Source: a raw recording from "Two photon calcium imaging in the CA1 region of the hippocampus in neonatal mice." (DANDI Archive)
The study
The authors image hippocampal CA1 by two-photon microscopy in unanaesthetised, head-fixed mouse pups aged 5 to 12 days, usually recording spontaneous movements too, to ask how pyramidal cell and interneuron activity relates to movement and whether this changes with age.

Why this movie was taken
It is one of many spontaneous-activity recordings across ages; this excerpt was not chosen for its content and may be uneventful. Postnatal day 8, wild-type (Swiss) pup, CA1 pyramidal cell layer. GCaMP6s (AAV1, synapsin promoter, injected into the ventricle at P0) is expressed in pyramidal cells and interneurons, which are not distinguished here. One grey panel; brightening reports calcium rises. No stimulus. Recorded movements: twitches at 7.9, 9.8, 20.0 and 39.9 s; unclassified movements at 28.3-30.5 and 50.0-52.4 s. The clip covers 0 to 59.5 s in 215 frames, about 0.28 s apart, each averaging 3 raw frames. Pixels are nominally 1 µm (about 324 x 330 µm shown). Motion-corrected by the authors, edges trimmed, lightly smoothed; fixed contrast over a narrow raw range, gamma 0.8. Movements can shift the focal plane, so brightness changes may not be calcium. Bleaching is uncorrected; orientation may be rotated or mirrored.

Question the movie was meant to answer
When and where does fluorescence change in the CA1 pyramidal layer, and does it bear any relation in time to the pup's movements?

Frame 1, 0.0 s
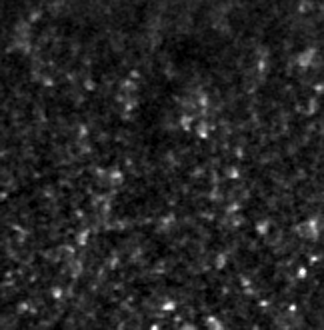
The CA1 pyramidal layer of an eight-day-old pup is a densely packed sheet of pyramidal cell bodies, threaded by interneuron axons and dendrites, and at this moment it appears mostly quiet. GCaMP6s brightens when calcium enters a firing neuron, rising over a few hundred milliseconds and fading over a second or more, so each frame reports recent spiking only coarsely. Most of the tissue here is near baseline. A few compact spots and some partial rims, probably cytoplasm around indicator-poor nuclei, stand out, but one frame cannot tell active cells from cells that express more indicator or hold more resting calcium. The smallest bright points, denser in one part of the field, may be processes or tips of somata cut by the focal plane.

In other work at this age, CA1 fires in synchronous bursts, and twitches during sleep are often followed by activity, probably through sensory feedback relayed via the entorhinal cortex. Around the start of the second week, that coupling weakens as perisomatic inhibition matures. This pup sits near that transition, so the test is whether groups of cells light up after its twitches, the first at 7.9 s, or independently of them. No population burst is evident at the start.

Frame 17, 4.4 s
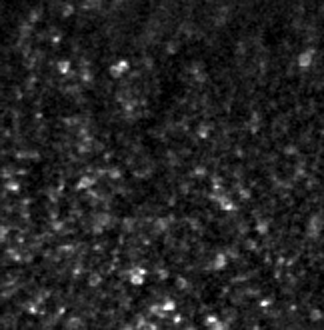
Small, scattered groups of neurons are firing in turn, and by 4.4 s a fresh set has become active with no recorded movement in the clip so far. Several spots that were bright at the start, including a cluster in the upper middle, faded over 2 to 3 s, as expected if calcium was being cleared after earlier spiking. That makes them more likely recently active cells than strong expressers. A few compact spots lit by 0.8 s and then dimmed similarly.

From about 3.6 s, a tight cluster of ring-shaped somata brightened, followed by 4.4 s by a neighbouring pair and other cells far apart. The rings support the reading of cytoplasmic indicator around darker nuclei. Other somata stayed put, which argues against a large focal shift. The near-coincidence suggests shared input, perhaps a small spontaneous network event, but most of the layer remains dim. Because this precedes the 7.9 s twitch, feedback from that twitch cannot explain it.

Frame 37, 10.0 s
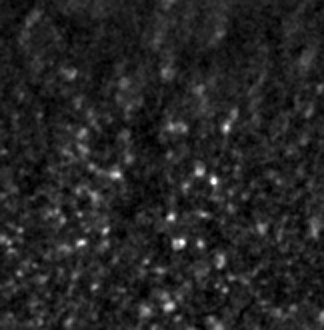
The network first builds to a broad, modest rise with no recorded movement, goes quiet, then recruits a smaller set of neurons after the 7.9 s twitch. The event already under way at 4.4 s kept growing as many more cells lit across the lower layer, and the layer-wide signal peaked at about 5.3 s, higher than at any time after the twitch. The ring-shaped cluster and its companions then dimmed in place over 2 to 3 s, consistent with calcium clearance after a brief bout of firing, and by 8.3 s the layer was dim.

Signal climbs again from 8.6 s, about 0.7 s after the twitch, and peaks at 9.2 s with several separate spots bright; most persist at 10.0 s, when a close pair has strengthened and a few more cells have joined. This onset precedes the 9.8 s twitch, so that movement cannot have started it. The delay suits sensory feedback from the first twitch, but the larger movement-free event at 5.3 s means chance remains possible. Several cells lose signal within one frame at 8.1 s, as the upper tissue blurs and streaks, so a small focal shift may account for some gains and losses. Most of the layer did not join in.

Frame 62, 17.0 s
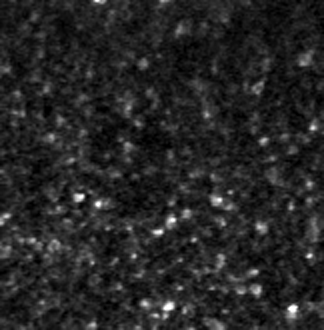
Different small groups of neurons keep taking turns, and the newest group fires at about 17.0 s, some 7 s after the last recorded twitch. By 11.1 s, within 1.3 s of the 9.8 s twitch, a pair of neighbouring somata and two cells far from them had brightened. The pair then dimmed gradually over about 6 s, which fits calcium clearance after a strong burst. One distant cell stayed bright throughout, suggesting repeated firing or high resting calcium. Twitch feedback is possible, but the tissue was blurred at 10.0 s, so refocusing could explain some of these onsets.

The group active at 10.0 s had mostly faded by 13.3 s, and a curved, process-like structure dimmed by 15.8 s. A few spots lit briefly between, before many separated somata brightened together by 17.0 s. Several persistent cells held position, arguing against a large focal shift. This is probably a small, internally generated network event, still far from layer-wide, and it weakens the case for twitches as the main trigger.

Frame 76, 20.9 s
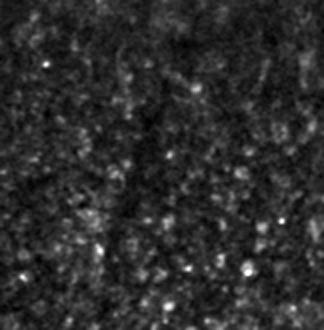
The layer now shows its broadest rise in calcium so far, and it straddles the 20.0 s twitch: a diffuse signal starts first and most cells follow. The group active at 17.0 s was joined by a few more cells by 17.5 s, then mostly faded by about 19 s, as expected from calcium clearance after a short bout of firing. From 19.5 s, before the recorded twitch, the diffuse signal and a few spots begin to climb, reaching about a fifth of the eventual rise by 19.7 s. Cell bodies, several ring-shaped, brighten mainly at 20.6 to 20.9 s, across the field. The diffuse part probably comes from dendrites and axons, or from out-of-focus cells.

The delay of the cellular recruitment, about 0.6 to 0.9 s, fits sensory feedback from the twitch and partly restores the case that the 17.0 s event weakened. That feedback cannot explain the early diffuse climb, which could reflect spontaneous input, arousal or small movements that were not scored. Some persistent somata stayed in place, but newly visible elongated processes and softened tissue texture from 19.5 s suggest some focal shift.

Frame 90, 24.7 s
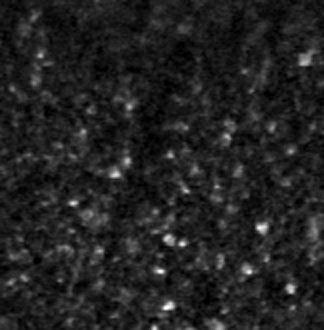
The broad response around the 20.0 s twitch peaks at about 21.4 s and then subsides, while a few new cells fire on their own. By 21.4 s many somata are brighter, including two neighbours left of centre and a soma with a process trailing from it. These cells hold their signal for about 2 s and then dim over 2 to 3 s at different rates, as do a ring-shaped cluster and the diffuse signal. That gradual decline in fixed positions fits calcium clearance and supports real firing in many of these cells, although the tissue also sharpens abruptly just after 20.9 s, so refocusing may inflate the peak.

Recruitment is staggered: two spots beside an elongated process light by 22.2 s. A close pair appears at 24.2 s and another isolated cell at 24.7 s, over 4 s after the twitch and before any further recorded movement. These late onsets are probably spontaneous. A soma near the upper-right edge, bright at the start of the clip and faint at the twitch, also recovers from 23.4 s, but this could simply be the focal plane settling. Twitch feedback may therefore explain part of the broad rise but not the continuing sparse activity.

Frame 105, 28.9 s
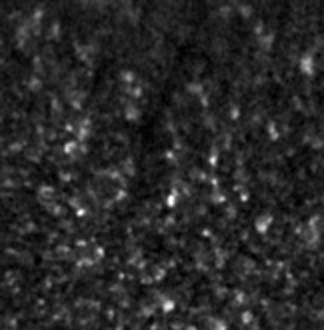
The network falls quiet and then starts a broad rise well before the movement recorded at 28.3 s, which continues into it. From 24.7 to 26.1 s the close pair of somata and several other cells dim steadily in place, fitting calcium clearance after their late bouts of firing, and the layer-wide signal reaches a low. It turns upward at about 26.5 s: a few spots appear at 26.7 s, an arc of small spots low in the layer by 27.5 s, and several more cells by 27.8 to 28.1 s. By then about half of the later peak in diffuse signal has already built up. Feedback from the recorded movement cannot have started this; spontaneous network activity, arousal, preparation for movement or undetected motion could.

At 28.4 s the upper tissue is smeared and about as many cells lose signal abruptly as gain it, so the focal plane moves as the pup does. By 28.9 s many more somata and rims stand out, along with diffuse signal probably from neuropil. Sensory feedback or movement-related input could add these cells, as in the 20.0 s event, but part of the cell pattern is replaced and refocusing probably contributes. Gradual decay in fixed positions would favour firing; a return of the old pattern would favour refocusing.

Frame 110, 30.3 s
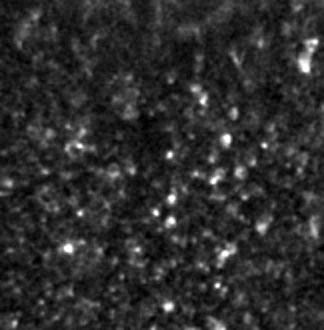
Neurons are being recruited one after another while the pup is still moving, so the network response is a staggered sequence rather than one synchronous burst. By 29.2 s a touching pair of somata and a cell in the central column brighten, and a soma toward the lower left follows by 29.5 s. Another right of centre rises from faint at 29.5 s to strong by 29.8 s. A two-lobed cell and several smaller spots join by 30.0 to 30.3 s, while the bright cell near the right edge and its neighbour keep strengthening.

Several early cells dim in place, fitting calcium clearance. Unchanged somata nearby and the steady positions of new cells make a focal shift an unlikely cause of most of these onsets, though a Y-shaped process newly visible at 30.0 s may reflect one. The old pattern has not returned. Ongoing movement feedback or arousal could be driving successive cells, but local spontaneous activity also fits.

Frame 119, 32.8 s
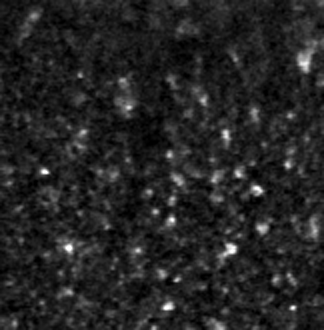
The response to the 28.3-30.5 s movement is winding down, yet a few cells still start firing after the pup has stopped moving. The central column of somata, the paired cells to its right and the bright cell near the right edge dim gradually in place over about 2 s, and the diffuse signal weakens. That is the decay the 28.9 s note set as a test. It favours calcium clearance after real firing in these cells, though it does not exclude a focal shift at onset.

Onsets remain staggered. A spot on the left lights by 30.6 s. By 31.1 s a soma beside the central column and another right of centre have brightened, the latter staying strong to 32.8 s. One lobe of the soma with a trailing process strengthens until about 32.0-32.3 s while the process side fades, so this may be two adjoining cells. An upper-middle cluster follows from 31.7 s. Lingering network excitation could drive these late cells, but spontaneous firing fits equally well.

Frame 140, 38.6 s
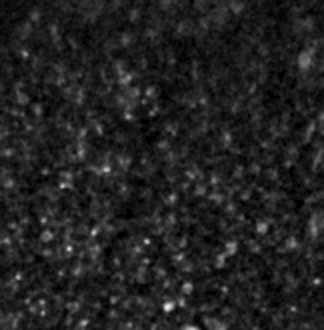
With no movement recorded, the network produces a second, modest rise about 3 to 5 s after the 28.3-30.5 s movement, then drifts back toward baseline. The somata left bright by the movement first dim in place until about 33.4 s, fitting calcium clearance. The layer-wide signal then climbs again to a broad maximum near 35 s as more cells join, before falling steadily; by 38.1 s the field is mostly dim.

Recruitment is staggered and scattered. A soma in the lower left brightens by 33.6-33.9 s, followed from 34.2 s by a spot beside it along a thin, process-like bridge. A neighbour of the bright right-edge cell also joins by 34.2-34.5 s. A cell right of centre, dim at 33.9-34.2 s, brightens strongly by 34.5-34.8 s, so it probably fired a second bout. Another soma on the left follows by 35.0 s and a ring-shaped one by 36.1 s; each then fades gradually. Excitation outlasting the movement could contribute, but a small, internally generated network event fits as well, like the movement-free rise near 5 s. The two lobes noted earlier, about 10 µm apart, fade to similar brightness, supporting two adjoining cells. This quiet provides a useful baseline for the 39.9 s twitch.

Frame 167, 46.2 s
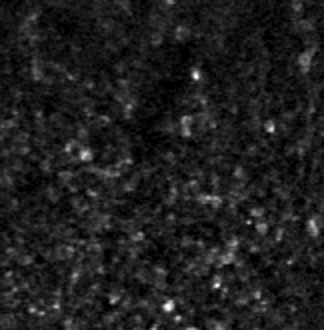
A cluster of neurons becomes active within about 0.6 to 1.2 s of the 39.9 s twitch, then other cells take over as the first set goes quiet. A few cells were already firing before it: a thin process-like structure on the left and a compact spot low in the layer light from 38.9 to 39.2 s. At 40.0 s the layer is still dim, but at 40.6 s cells brighten together across the field, and by 41.1 s a soma right of centre, another below it and several compact cells lower down are bright. Most of these dim in place over 2 to 5 s, fitting calcium clearance. The first soma fades until 44.2 s, then brightens again by 45.0 s, so it probably fires a second bout.

The delay fits sensory feedback, and although the rise is weaker than after the 20.0 s twitch, its onset is just as tightly timed. Almost no cells lose signal abruptly as these gain it, so refocusing is a minor concern, though smeared tissue at 40.0 s leaves it possible for some. A ring-shaped cell near the centre lights by 41.7 s, an upper-middle cell by 45.6 s and a pair on the left by 46.2 s. The last two come nearly 6 s or more after the twitch and so are probably spontaneous.

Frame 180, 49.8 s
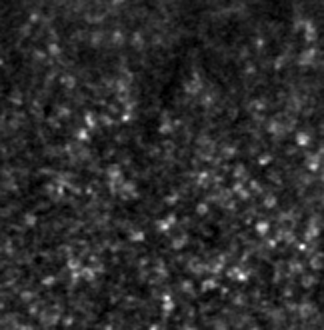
Activity builds for more than a second before the movement recorded at 50.0 s, first one cell at a time and then broadly. The upper-middle cell and the pair on the left dim in place over about 2 s, fitting calcium clearance. Individual cells then take over: one at the right edge by 47.5-47.8 s, a rounded soma right of centre by 48.4-48.7 s, and another near the right edge and one on the left by 48.9-49.2 s. The diffuse signal climbs alongside them from about 48.1 s, and by 49.8 s small clusters, rings and diffuse signal have brightened across much of the field.

About a quarter of the eventual rise is in place by 49.5 s, so feedback from the recorded movement cannot have started it. A spontaneous network event, or input linked to arousal or movement preparation, fits better, echoing the early climb before 28.3 s. The larger step at 49.8 s is harder to assign, because it lies within one frame interval of the recorded onset, and undetected motion is possible throughout. A heart-shaped soma and the right-edge cell hold position, but tissue texture changes from 48.7 s, so refocusing may add to the breadth.

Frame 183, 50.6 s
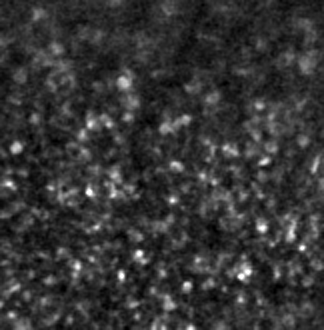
The broad rise that began just before the 50.0 s movement carries on into it, with neurons joining one after another, but the tissue is also moving through the focal plane. By 50.0 s a compact cell left of centre and one in the lower-left cluster have brightened sharply. An upper-middle soma follows by 50.3 s, and a round soma near the left edge by 50.6 s. Lower in the layer, two cells climb over successive frames to 50.6 s, as expected if calcium builds up during a burst. Input tied to the movement, or the event already under way, could be driving them.

Several losses are too fast for calcium clearance with GCaMP6s: the bright right-edge soma dims and a rounded central cell largely disappears within about 0.3 s, while lower-left rings lose their outline. With the upper tissue smeared at 50.0 s, this points to a focal shift, so abrupt onsets are ambiguous. A soma right of centre and a small spot beside it hold position, so the shift is probably modest or uneven.

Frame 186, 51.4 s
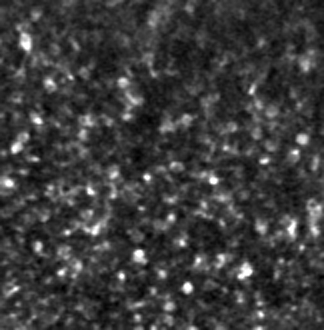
The network is at its most widespread so far in this movement, with cells joining over successive frames while the pup keeps moving. Several somata brighten in steps, as expected if calcium builds up during repeated spiking. They include a cell with a thin trailing process at the upper left, a soma below it, a compact cell right of centre and a round one near the right edge, all strong by 51.2 to 51.4 s. A neighbour of the bright left-edge soma joins by 51.2 s, and several lower somata that rose by 50.9 s stay bright, suggesting continued firing. Movement feedback or arousal could be sustaining this recruitment, even though the rise began before the recorded onset.

The focal plane has probably also changed: beneath the steady upper-middle soma, a diffuse cell gives way to a branched, process-like shape by 50.9 s, and an elongated process appears on the right by 51.4 s. Some new cells, especially in the upper tissue, may therefore have come into focus rather than started firing.

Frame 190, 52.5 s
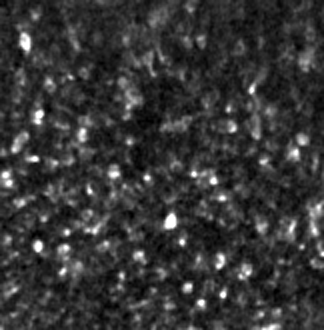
Activity changes hands as the 50.0-52.4 s movement ends: cells recruited earlier begin clearing calcium while a smaller set starts or intensifies its firing. The clearest case is a central soma, a small spot at 51.4 s, which brightens in every frame until about 52.3 s and stays strong at 52.5 s. That climb over roughly 0.8 s fits calcium building up through a burst, and its neighbours hold position, so refocusing is an unlikely cause. A lower-left soma strengthens by 51.7 s, a spot right of centre appears by 52.0 s, and two compact cells lower down emerge between 52.0 and 52.5 s.

Meanwhile a soma below and left of the central one, the two-lobed lower-right cell and the upper-middle soma dim progressively in place, as expected after firing. Continuing movement feedback could drive the late recruits, but so could local excitation outlasting the initial event. The process on the right now extends downward as a longer, faint strand, probably a neurite still coming into focus, so a small shift persists in the upper tissue.

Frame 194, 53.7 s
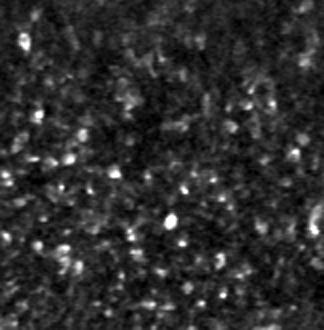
The network is settling after the 50.0-52.4 s movement, yet new cells keep firing in turn over the next second, much as they did after the 28.3-30.5 s movement. On the left, a faint soma jumps to bright by 52.8 s beside two steady neighbours and stays bright, so a burst of spikes is likelier than refocusing. A left-edge soma and a pair of small spots left of centre build up from 52.8 s, a compact cell just above the central soma lights by 53.4 s, and two members of the lower-left cluster strengthen by 53.7 s.

Meanwhile the bright soma beside that cluster and several cells right of centre dim progressively in place, fitting calcium clearance. The central soma stays strong, probably through continued firing or slow indicator decay. Excitation outlasting the movement could drive the late cells, but spontaneous firing fits too.

On the upper right, the strand fades as two spots and a thin arch emerge; this could be local activity or residual focal drift.

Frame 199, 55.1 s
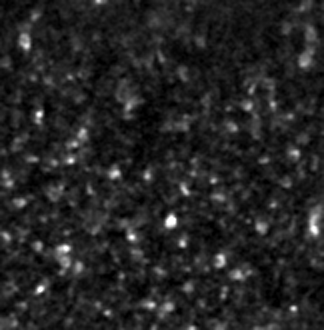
The network is now mostly recovering: about 1.3 to 2.7 s after the movement ended, calcium is falling in most recruited cells while only a few begin firing. The late-recruited somata on the left, the left-edge pair and the compact cells low in the layer dim progressively in place, and the diffuse signal weakens. Fixed positions and gradual decline favour calcium clearance over refocusing. The central soma fades only slightly, so it may still be firing.

The clearest new recruit lies just below the lower-left cluster. It is barely visible at 53.9 s, appears at 54.2 s and climbs to 54.8-55.1 s while its neighbours stay put or dim, as expected for a burst in a single cell. A lower-right cell also strengthens slightly by 55.1 s, as does a small spot below it. Such isolated onsets are probably spontaneous, though lingering excitation remains possible.

The upper-right arch and spots dim without moving, so the tissue is steady from frame to frame. It may not be back at its resting depth, however: one soma low in the layer, bright through most of the clip, is still at little more than half its usual strength. Suppression of that cell during the movement is the other possibility.

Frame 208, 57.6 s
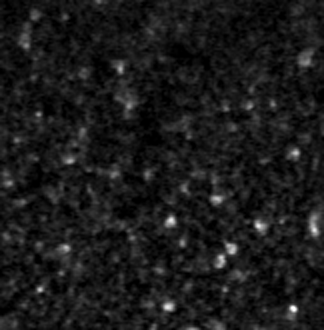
The layer is returning to sparse, one-by-one firing, 3 to 5 s after the last recorded movement. The central soma, which held its signal until about 56 s, now dims steadily in place, as do the lower-left cells, the left-edge pair and the diffuse signal. Calcium is probably being cleared as their firing stops.

Against this decline, a soma touching the C-shaped cell lower right of centre appears by 55.6 s, stays weak for about 2 s, then brightens sharply at 57.6 s. A few spikes followed by a stronger bout would explain these two steps, and its C-shaped neighbour holds position and only fades slowly, so refocusing is unlikely. A soma farther right strengthens by 55.9-56.2 s; an elongated cell above the touching pair and an upper-middle cell follow by 56.7-57.0 s. These staggered onsets resemble the 33.9-36.1 s activity and are probably spontaneous.

The soma low in the layer that had been about half its usual brightness since the movement regains it between 55.1 and 57.0 s. Renewed firing or release from suppression could do this, but so could the tissue settling back to its resting depth. The upper-right process brightens briefly around 55.6-55.9 s, then fades, leaving local activity or slight focal drift possible.

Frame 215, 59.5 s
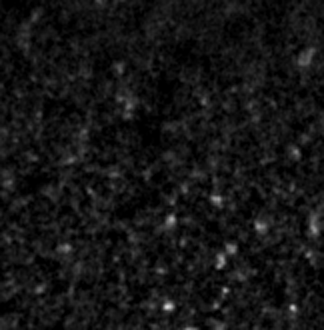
The layer ends the clip very quiet, about 7 s after the last recorded movement. The soma touching the C-shaped cell, which brightened sharply at 57.6 s, dims steadily after 58.1 s, while its neighbour, the soma to their upper right and cells across the upper layer also fade in place. This fits calcium clearance after firing. Yet the whole field falls below any level it reached earlier in the clip and its fine texture softens, so focal drift or lower background activity probably adds to the dimming. One compact soma low in the layer stays bright, but it was bright for most of the clip, so strong indicator expression or high resting calcium explains it better than current firing.

New activity is minimal: a small spot near that soma lights by 58.1 s and mostly fades by 59.5 s, and another just above it strengthens by 59.5 s. These are probably brief, spontaneous events in small processes or the edges of somata.

Over the whole clip, broad rises cluster around the 20.0, 28.3 and 50.0 s movements, and smaller ones follow the 7.9 and 39.9 s twitches. But signal was already climbing before all three larger rises' recorded onsets, and comparable small rises came without movement. That suggests partial coupling, though focal shifts and so few events leave it unproven.

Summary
CA1 pyramidal cells and interneurons fire sparsely in this clip; GCaMP6s reports their calcium within a few hundred milliseconds and fades over seconds. Small, changing sets of neurons took turns throughout, and modest layer-wide rises peaked at about 5.3, 17.2 and 35 s with no movement in the preceding 4 s. Small groups of cells lit about 0.7 to 1.3 s after the 7.9 s twitch and 0.6 to 1.2 s after the 39.9 s twitch; the 9.8 s twitch was followed by few. Larger rises accompanied the 20.0 s twitch (peak near 21.4 s) and the 28.3-30.5 and 50.0-52.4 s movements. In each of these three, the diffuse signal was already climbing before the recorded onset, from about 19.5, 26.5 and 48.1 s, while most cell bodies joined within about a second after it. Recruitment was staggered, and new cells joined for seconds after movement ended. Most then dimmed in place, as expected when calcium is cleared, and the layer was very quiet by 59.5 s. Probably, input linked to movement or arousal acts on a network that also generates its own activity. Focal shifts at movement onset altered the broad rises to an unknown extent.

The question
The movie answers this partly. Fluorescence changes in scattered cells throughout the layer, and the broadest changes cluster around the 20.0, 28.3 and 50.0 s movements. Cells brightened more often 0.3 to 1.5 s after movement onset than expected if the movements were placed at random in the clip; the 9.8 s twitch was at chance. The 20.6-21.4, 28.9-30.3, 40.6-41.1 and 49.8-52.5 s frames show this best; the dim 26.1, 38.1 and 59.5 s frames give the contrast. The relation is loose, because rises near 5.3, 17.2 and 35 s needed no movement, the 5.3 s one was larger than the 7.9 s response, and the three largest rises began early. In another recording of this pup, broad rises followed two of three movement onsets by about a second, but the largest, at about 34 s, had no movement recorded. Direction of cause is therefore unresolved. Tissue smears at several movement onsets, some cells lose signal abruptly then, and a landmark soma low in the layer weakens during the last movement and recovers by 57 s, so refocusing contributed. Six movements in one clip cannot establish coupling or its change with age.

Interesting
1. Signal climbed before movement was recorded: about 0.5 s before 20.0 s, and nearly 2 s before 28.3 and 50.0 s, when up to half of the eventual rise had built up. This could reflect spontaneous network activity, arousal, motor preparation or undetected motion. I am moderately confident of the lead, which exceeds the frame interval, but not of its cause. Muscle recordings and faster imaging, aligned across many movements, would test it.

2. Recruitment during movement was staggered, with late cells such as the central soma climbing to about 52.3 s. Excitation may spread locally, or inputs may arrive in succession. I am moderately confident of the staggering, but not of its cause. Repeated movements would show whether the order recurs; labelling interneurons and silencing entorhinal input would test the mechanism.

3. A soma low in the layer, bright through most of the clip, fell to about half its strength at 52.5 s, when many others were bright, and recovered by 57 s. Movement-related inhibition is possible, but a focal shift is likelier. Confidence in inhibition is low. A calcium-insensitive second fluorophore, or volumetric imaging, would separate them; blocking inhibition would follow.

